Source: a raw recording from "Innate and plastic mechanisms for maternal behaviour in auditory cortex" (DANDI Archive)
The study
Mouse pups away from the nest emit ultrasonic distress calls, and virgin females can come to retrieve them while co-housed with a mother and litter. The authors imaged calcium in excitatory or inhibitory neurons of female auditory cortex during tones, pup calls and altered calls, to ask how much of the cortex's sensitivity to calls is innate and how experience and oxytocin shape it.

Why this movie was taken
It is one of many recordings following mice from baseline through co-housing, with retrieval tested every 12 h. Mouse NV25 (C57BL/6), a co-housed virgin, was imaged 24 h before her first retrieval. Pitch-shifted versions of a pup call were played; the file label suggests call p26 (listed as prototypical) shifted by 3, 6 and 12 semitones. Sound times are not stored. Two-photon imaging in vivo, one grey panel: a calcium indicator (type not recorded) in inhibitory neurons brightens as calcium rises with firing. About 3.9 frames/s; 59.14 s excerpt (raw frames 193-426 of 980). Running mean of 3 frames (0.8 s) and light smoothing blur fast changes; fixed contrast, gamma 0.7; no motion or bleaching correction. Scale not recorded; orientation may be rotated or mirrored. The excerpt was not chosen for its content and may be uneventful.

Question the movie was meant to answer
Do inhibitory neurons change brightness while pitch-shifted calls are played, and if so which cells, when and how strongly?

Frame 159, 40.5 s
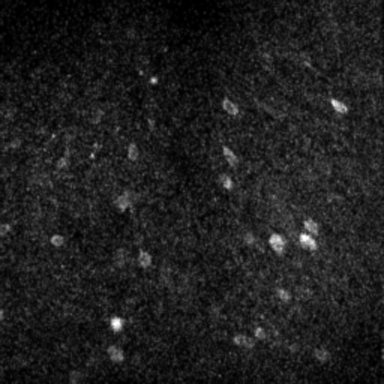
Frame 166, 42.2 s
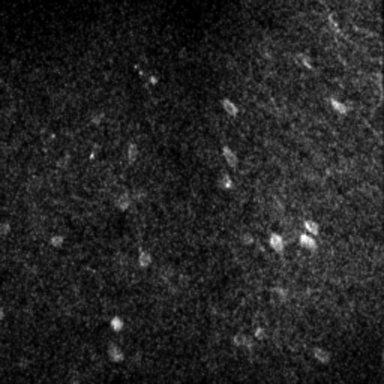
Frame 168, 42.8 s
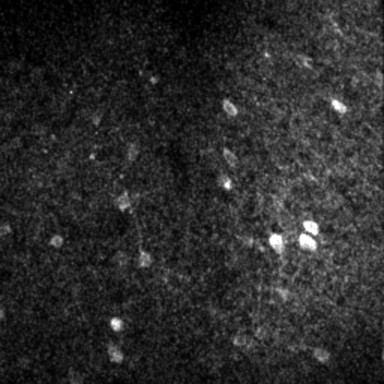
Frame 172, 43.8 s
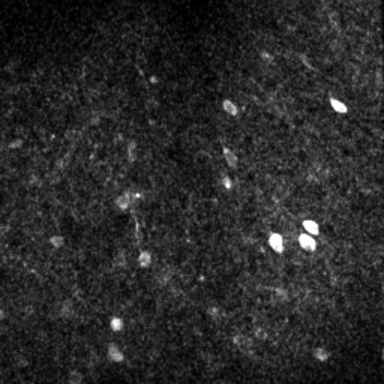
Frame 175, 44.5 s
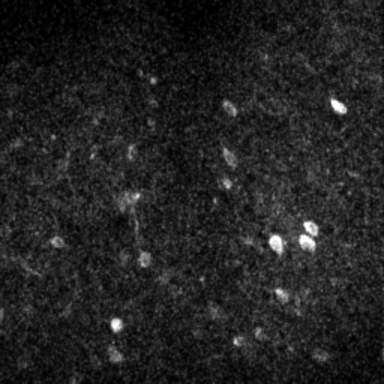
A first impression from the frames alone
A surge of inhibitory activity seems to start in fine processes at one corner and cross the tissue in about two seconds. Seen: winding neurites and haze beyond the upper-right cell brighten by 41.7-42.2 s, while the left side has hardly changed. The trio's side is bright at 42.8 s, the left processes at 43.8 s and the branched process at 44.3-44.5 s. Known: cortical activity can travel, and indicator in dendrites or axons reports local calcium. Inference: a travelling front, or input arriving at dendrites before somata fire. That is much slower than a direct sound response would be expected to spread, so it may reflect brain state or local circuit recruitment rather than a call. The 0.8 s running mean limits the timing.

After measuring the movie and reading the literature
One surge crossed the field before the call
In a female mouse's auditory cortex, one strong surge of inhibitory-neuron calcium rose first at one corner and about a second later on the far side, starting slightly before the pup-call response would be expected if the call rhythm seen in other recordings applies here.

What could not be tested comes first. Sound times and behaviour are not stored, so the cause of this surge is unknown. A test of one of its main claims, that it starts in fine processes, came out against it.

What is seen is one surge that crosses the field in order. Neuropil half-rise runs from frame 165.4 at upper right to 169.8 at lower left, 1.1 s apart (1.8 s from the first rise), and a plane explains 90% of it. Averaging cannot make this. Simulated simultaneous surges with the film's noise and amplitudes gave at most 1.2 frames across the field, against 2.6 observed. A scan gives at most one frame, and lateral movement was at most 0.4 px in frames 151-174. A small focus shift remains possible, as one of five bright puncta swung from +2.4 to -2.0 z.

Winding processes do light up early at upper right. My first mask showed them leading, but it was chosen on those frames. With masks chosen elsewhere they rose with the haze or later, and somata lagged their surround in 7 of 11 cells by a median of only 0.12 frame. Dendritic input before firing is therefore not supported.

Is it a sound response? Four other movies respond every 40 frames at one phase. I infer a call clock, though this film alone does not show it (p=0.40) and neither does the same mouse's baseline film (p=0.08). On that clock the four large surges in this field lie on every third trial, chance 0.013, noticed after the fact. Three of the four begin 0.7-2.4 frames after trial start; the one in question begins 3.2 before it at upper right and 1.0 after it on the left. An ongoing event overlapping with a call response fits best, at about even odds. Against it, the left was also 1-2 frames early, my evoked template was scaled to the left and so cannot prove an evoked part there, and some trials in other mice also rise early.

The order itself is partly ordinary here. The right led the left in 10 of 12 two-sided surges in the two same-field films, called or not; two were reversed, and four lags are within what scanning could give. At half-rise this surge's right-left lag (1.74 frames) is no larger than that of an evoked one (1.88). The strong upper-right lead was seen once and never repeated.

Cortical waves that meet sensory responses are known (PMC9722264). What is left is a new case: one mouse, one field, inhibitory cells. The source paper could not be opened. The raw 980 frames with sound and running records would decide it.

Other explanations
(1) Wholly ongoing wave that met the trial window by chance: ~0.27. For: left onset early, and a comparable field-wide surge at frame 67 is mid-trial. Against: it falls on the third-trial class of the other large surges. 
(2) Wholly sound-evoked, with region-specific latency or tuning: ~0.15. For: evoked surges here also go right to left (R-L half-rise 0.94-1.88 frames), so at half-rise this surge (1.74) is not unusual. Against: upper-right onset 4 frames before any evoked onset in this field. A timing shift of the sound would rescue it. 
(3) Movement or arousal: cannot be separated from the main account without behaviour records. 
(4) Axial focus shift: <0.05. None of 5 compact puncta exceeded |z|=3 in frames 160-176, but one swung from +2.4 to -2.0, so a small shift is possible. 
(5) Scan order, averaging or amplitude differences: <0.03 for this surge; see simulation. For weak lags, scan order could give up to ~0.7 frame between right and left regions, so 4 of the 12 surges are not informative. 
(6) Input arriving in dendrites before somata fire: not supported by the unbiased masks. Dendrite and axon cannot be told apart.

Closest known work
Nearest: PMC9722264 (opened), spontaneous slow waves crossing sensory cortex and sensory responses that depend on preceding waves. Same: ordered ongoing activity meeting sensory responses. Differs: sedated or state-controlled mice, wide-field or photometry, not inhibitory cells, not pup calls. Left as new: only the case, one two-photon field of inhibitory cells in auditory cortex of a co-housed virgin. 
PMC6338468 (opened): neuropil of striatal cholinergic interneurons rises up to 2 s before somata; here that lead was not established. 
PMC3733618 (opened): rat visual cortex waves at 98-118 mm/s under urethane; a ~1-s crossing of one two-photon field is slower, but no scale is stored. 
PMC8632658 (opened): states that spontaneous and evoked cortical activity propagates; imaging in barrel cortex. 
PMC8387235 (opened): pup-call photometry in auditory cortex of co-housed virgins; no spatial pattern. 
PMC13321355 (opened): brain-wide c-Fos; no timing.

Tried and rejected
Start in fine processes: failed with masks chosen on other frames. Upper right as the regular starting point: it led the right side by >0.5 frame in only 4 of 12 two-sided surges, three of them weak. Motion, splices, saturation: rejected. Simultaneous surge distorted by noise and amplitude: rejected. Scan direction: gradients vary in sign across movies and cannot exceed one frame. Trial rhythm from this film alone: not significant. Upper-right-minus-left z>5: only frames 164-171 here, none in rec_15980778. NOT TESTABLE: sound alignment, running, pupil, raw unaveraged frames, the other 746 raw frames.

